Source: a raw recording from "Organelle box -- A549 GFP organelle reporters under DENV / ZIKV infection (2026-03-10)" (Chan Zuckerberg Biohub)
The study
Live human A549 lung adenocarcinoma cells, each well carrying one GFP-tagged organelle marker, were imaged in 3D every 6 h on a spinning-disk confocal in four conditions: two uninfected replicate wells, one Dengue-infected and one Zika-infected. The collection allows organelle reporters to be compared with and without infection.

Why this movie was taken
It is one field of uninfected control well B4, with no virus. Left panel: GFP-tagged SLC3A2, a plasma membrane marker, as a maximum projection that may not span the cells' whole depth. Right panel: label-free phase of the same field, one plane, reconstructed from brightfield. Scale 0.353 µm per pixel. Only 4 frames, at 0, 6, 12 and 18 h after the first; filming began a few hours after virus was added to the infected wells. Cells can move, divide or detach unseen between frames. GFP is shown with gamma 0.7 and fixed contrast, and the brightest parts can saturate; bleaching, drift and focus are uncorrected. Fields of one well may overlap and are not independent replicates. Nobody chose this field for what it shows.

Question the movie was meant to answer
Without virus, how do the SLC3A2 signal, cell shape and cell coverage of the field compare across the 18 h, as a baseline for the infected wells?

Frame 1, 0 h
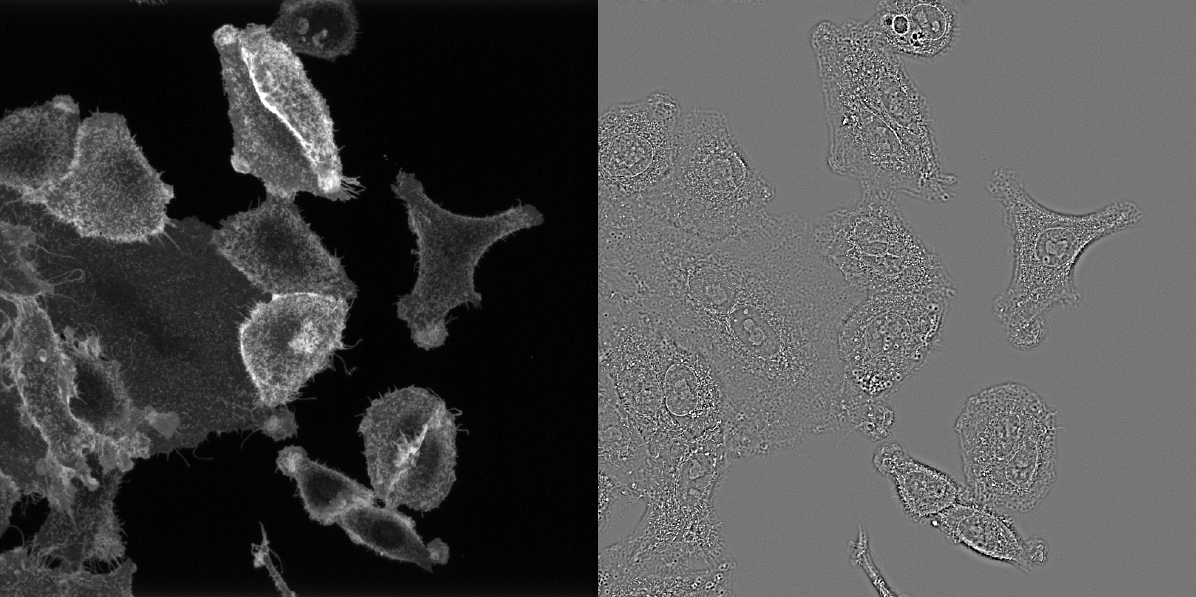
These A549 lung adenocarcinoma cells carry GFP on SLC3A2 (CD98 heavy chain), a single-pass glycoprotein that, in other work, escorts amino acid transporters such as LAT1 and xCT to the cell surface and binds β1 integrins, linking nutrient uptake to adhesion [PMC10562705]. The signal therefore reports how much tagged protein each cell holds and how its plasma membrane is folded. With no virus here, the series asks how far membrane, shape and coverage drift through ordinary growth and migration.

The cells are subconfluent, covering just under half of the field: a crowded patch on one side gives way to pairs and single cells with open substrate around them. SLC3A2 lies mainly at the surface, where short bright flecks are probably microvilli and ruffles, and fine filopodia or retraction fibres fringe the edges. It is brightest where neighbours meet, probably in part because two membranes stand edge-on there and add up in the projection. One very broad, flat cell is dim and sparsely flecked; phase shows two nuclei within it and no SLC3A2 border runs between them, so it is probably binucleate. Thin spreading, low expression or both could explain its dimness. An isolated cell has drawn out into three arms, suggesting migration, while a rounded cell at the field's edge, with vacuoles that carry some SLC3A2, may be stressed.

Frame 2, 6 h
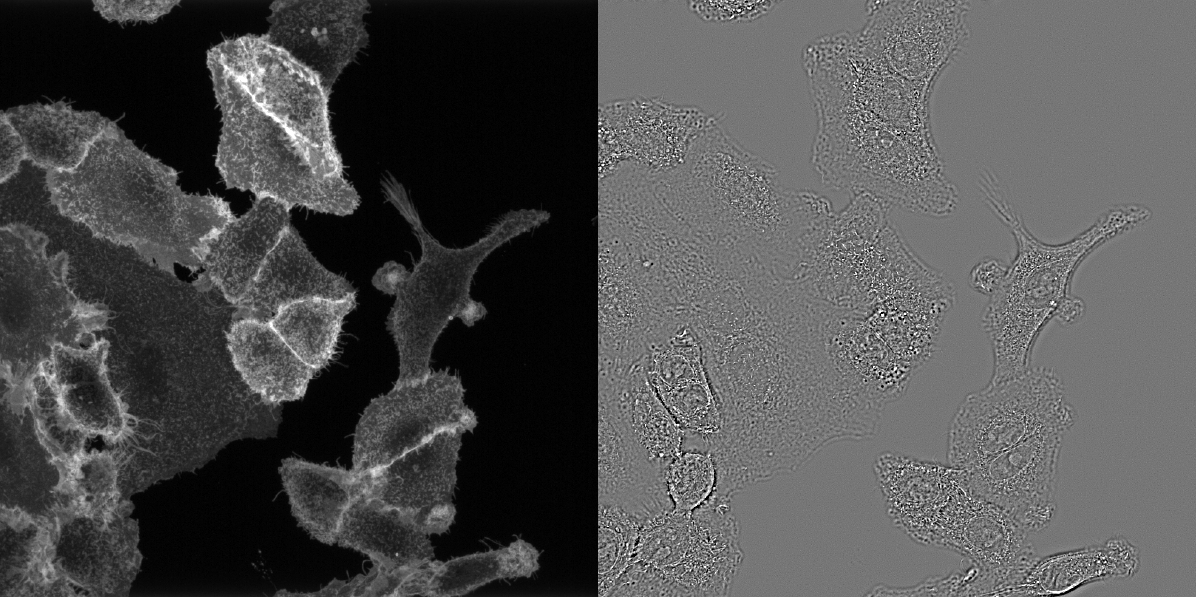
The cells are probably proliferating and knitting together. Beside the broad flat cell, two SLC3A2 outlines have become four, each now split by a thin, straight, SLC3A2-rich border. The lower pair fills almost the same area as its single predecessor, which fits a division with sisters staying attached. The upper outline already seemed to hold two apposed nuclei at 0 h, so its border may be late membrane partition rather than a fresh mitosis, and an incoming neighbour is also possible. In the crowded patch a cell that had one nucleus now holds two inside one compact, brightly rimmed outline, with at most a faint line between them; the cell below it has rounded up.

Migration is closing gaps too. A cell from the group beside the crowded patch has stretched over or along the flat cell, its ruffled front reaching this cluster. The three-armed cell now touches the pair below it, while one arm has thinned to a fan of probable retraction fibres, as if its actomyosin is pulling that end in; rounded lobes mark its flanks. The two lower pairs have also joined up.

The vacuolated cell has flattened against its neighbours, still carrying SLC3A2 bodies inside it, so the suspected stress was probably transient. The flat cell stays dim, and SLC3A2 otherwise remains at surfaces and contacts without an obvious overall shift.

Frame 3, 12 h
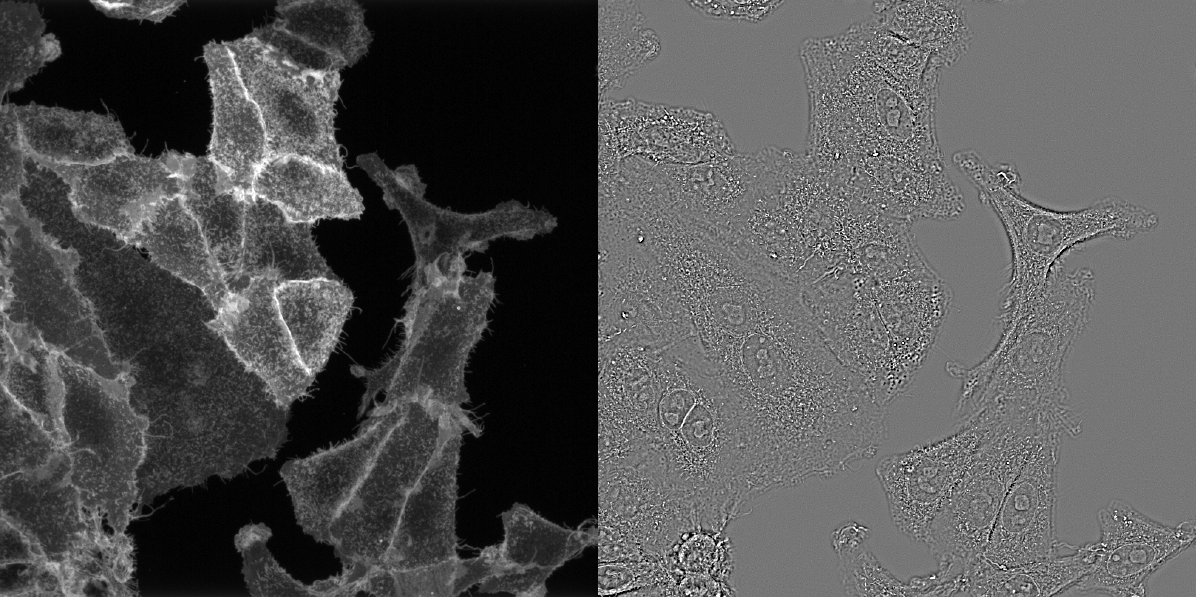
The separate groups are merging into a more continuous sheet while cells rearrange within it. The gap between the upper group and the middle cluster has closed along an SLC3A2-rich contact. The thick, overlapping ridge between the two upper cells has relaxed into a thin border, and a third bright cell now sits below them, either a new daughter or a neighbour that slid out from the overlap. Cell number has probably risen elsewhere too: the upper half of the middle cluster shows three cells instead of two, and a new border splits the dim outline at the top edge where the formerly vacuolated cell lay. Division or arrival could explain either.

One cell of the lower group has slid roughly 25 µm alongside the three-armed cell, meeting it with ruffled membrane, while three others lie elongated side by side; phase shows four nuclei here before and after, so this is movement without net division. The fibre fan I read as a retracting arm is now a thick, blunt arm, so that withdrawal was at most temporary.

The flat cell again shows two nuclei with no SLC3A2 border between them, favouring binucleation. The two-nucleus cell in the crowded patch has spread, and it too has no SLC3A2 border between its closely pressed nuclei, as if cytokinesis stalled or failed. A rounded, refractile cell below it could be mitotic or dying.

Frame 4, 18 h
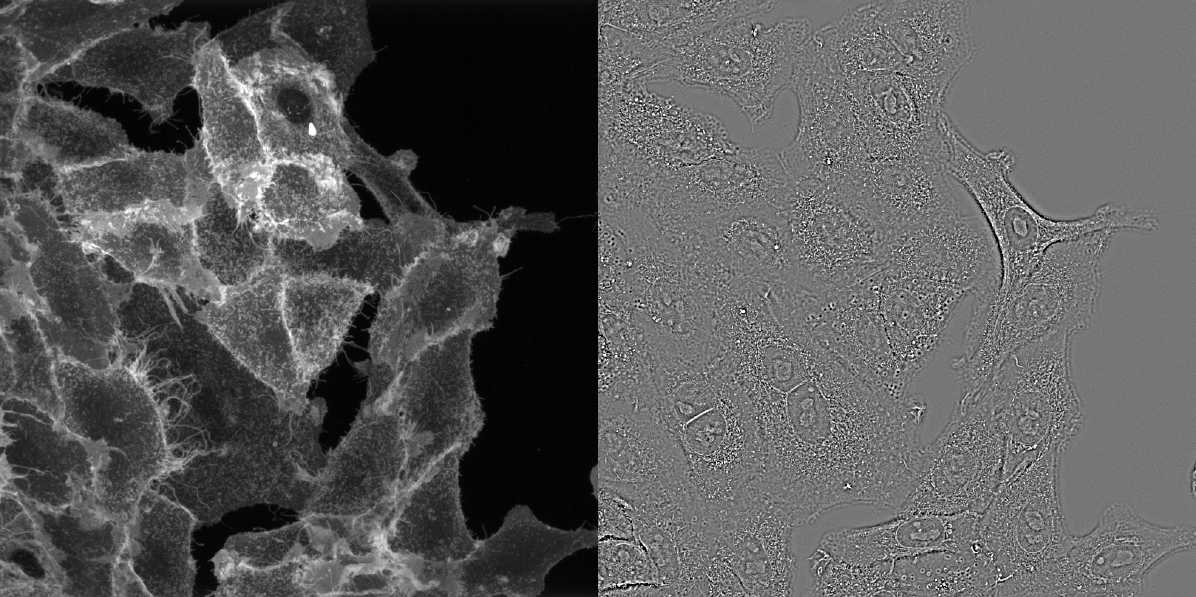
Uninfected cells are closing the sheet from within and sliding over one another. The lower group now meets the flat cell, leaving small gaps, while the three-armed cell reaches the upper group and a lower-group cell lies across part of it. More cells occupy the top and bottom margins, probably through immigration and division, yet about a quarter of the field stays open.

In the upper group and the middle cluster, several thin SLC3A2-rich borders have broadened into bright bands, probably overlapping lamellae and ruffles whose membranes add up in the projection. The flat cell is itself on the move: its two nuclei have shifted by roughly 20 µm toward the lower group, and it remains dim and binucleate-looking. The two-nucleus cell from the crowded patch, still without a border between its nuclei, has crept slightly over or along it, and that edge bears long, curling filaments: filopodia, or fibres drawn out as the two cells moved relative to each other.

The rounded cell is gone, with flattened cells around its former site, compatible with completed mitosis, though detachment is possible. As a baseline, coverage and overlap rise over 18 h while SLC3A2 stays at the surface, so local brightening alone need not mean higher expression.

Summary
SLC3A2 (CD98 heavy chain) is a surface glycoprotein that, in other work, supports amino acid uptake and integrin adhesion [PMC10562705]. Here its GFP tag outlines how uninfected A549 cells build a continuous layer. At 0 h the cells form a crowded patch, separate pairs and lone migrants, with SLC3A2 on microvillus-like flecks, ruffles and contacts.

By 6 h two outlines in the middle have become four, probably by division, though the upper one may already have held two nuclei; a neighbour stretches toward them and the three-armed cell touches the pair below. By 12 h the upper and middle groups have joined, extra cells appear in both, and the lower cells have slid past one another without a net gain of nuclei. By 18 h the lower group reaches the flat cell and the three-armed cell reaches the upper group.

Contacts alternate between thin borders and broad overlapping bands, so joined cells keep moving. Mitosis itself is never clearly seen; the rounded cells at 6 and 12 h are only candidates. The flat, dim cell persists throughout, apparently with two nuclei, and shifts by roughly 20 µm in the last interval.

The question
Partly answered. Coverage rises at every step, from about 48% of the field to 54, 62 and 74%, through spreading, immigration and probable division. Two other uninfected fields, one from this well and one from the replicate well, rise similarly (44 to 71% and 52 to 69%). Shapes change from separate ovals and armed cells (0 h) toward packed, polygonal or elongated cells (12 and 18 h), though the three-armed cell keeps its protrusive form.

SLC3A2 stays mainly at the surface and contacts; the vacuolated cell also holds some inside. Median signal over the covered area rises by about 29%, but sampled cells do not rise together: the flat cell changes little, the rounded oval pair dims as it spreads, and the thick spindle-shaped pair brightens as it flattens. The rise therefore cannot be read as higher expression. Its brightest bands at 18 h coincide with apparent overlap. Total SLC3A2 per cell remains unknown, because overlap, thickness, saturation and limited projection depth confound brightness. Three fields without an infected comparison show uninfected variation but cannot set its range.

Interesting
1. The broad cell remains dimmer than most neighbours at every time, with two nuclei and no SLC3A2 border between them at 0, 12 and 18 h. A second cell, in the crowded patch, seems to go from one nucleus at 0 h to two at 6 h and still shares one SLC3A2 outline at 18 h, and another field of this well has a broad two-nucleus cell too. Failed cytokinesis could produce such cells; in human hepatocyte organoids, binucleate cells form when a completed furrow regresses [PMC11090133]. For the broad cell, fusion is an alternative, and its SLC3A2 may be diluted over more membrane. Persistent dimness is firm, binucleation likely, the cause a guess. DNA staining, frequent imaging and full-depth integrated GFP per cell would test it.

2. Neighbouring cells seem to overlap rather than stop at contact, and long, curling filaments fringe cell edges over or along the flat cell, most densely at 18 h. They may be exploratory filopodia or fibres drawn out as the cells shift past each other. Overlap is likely, the filaments' origin uncertain. Minute-scale 3D imaging with actin and integrin labels would separate these.

3. The three-armed cell carries rounded lobes at 6 h, and a blunt arm replaces its fibre fan by 12 h. Bleb-like contractility may alternate with adhesive protrusion. My confidence is low with four frames; fast imaging with myosin or ROCK inhibition would test it.

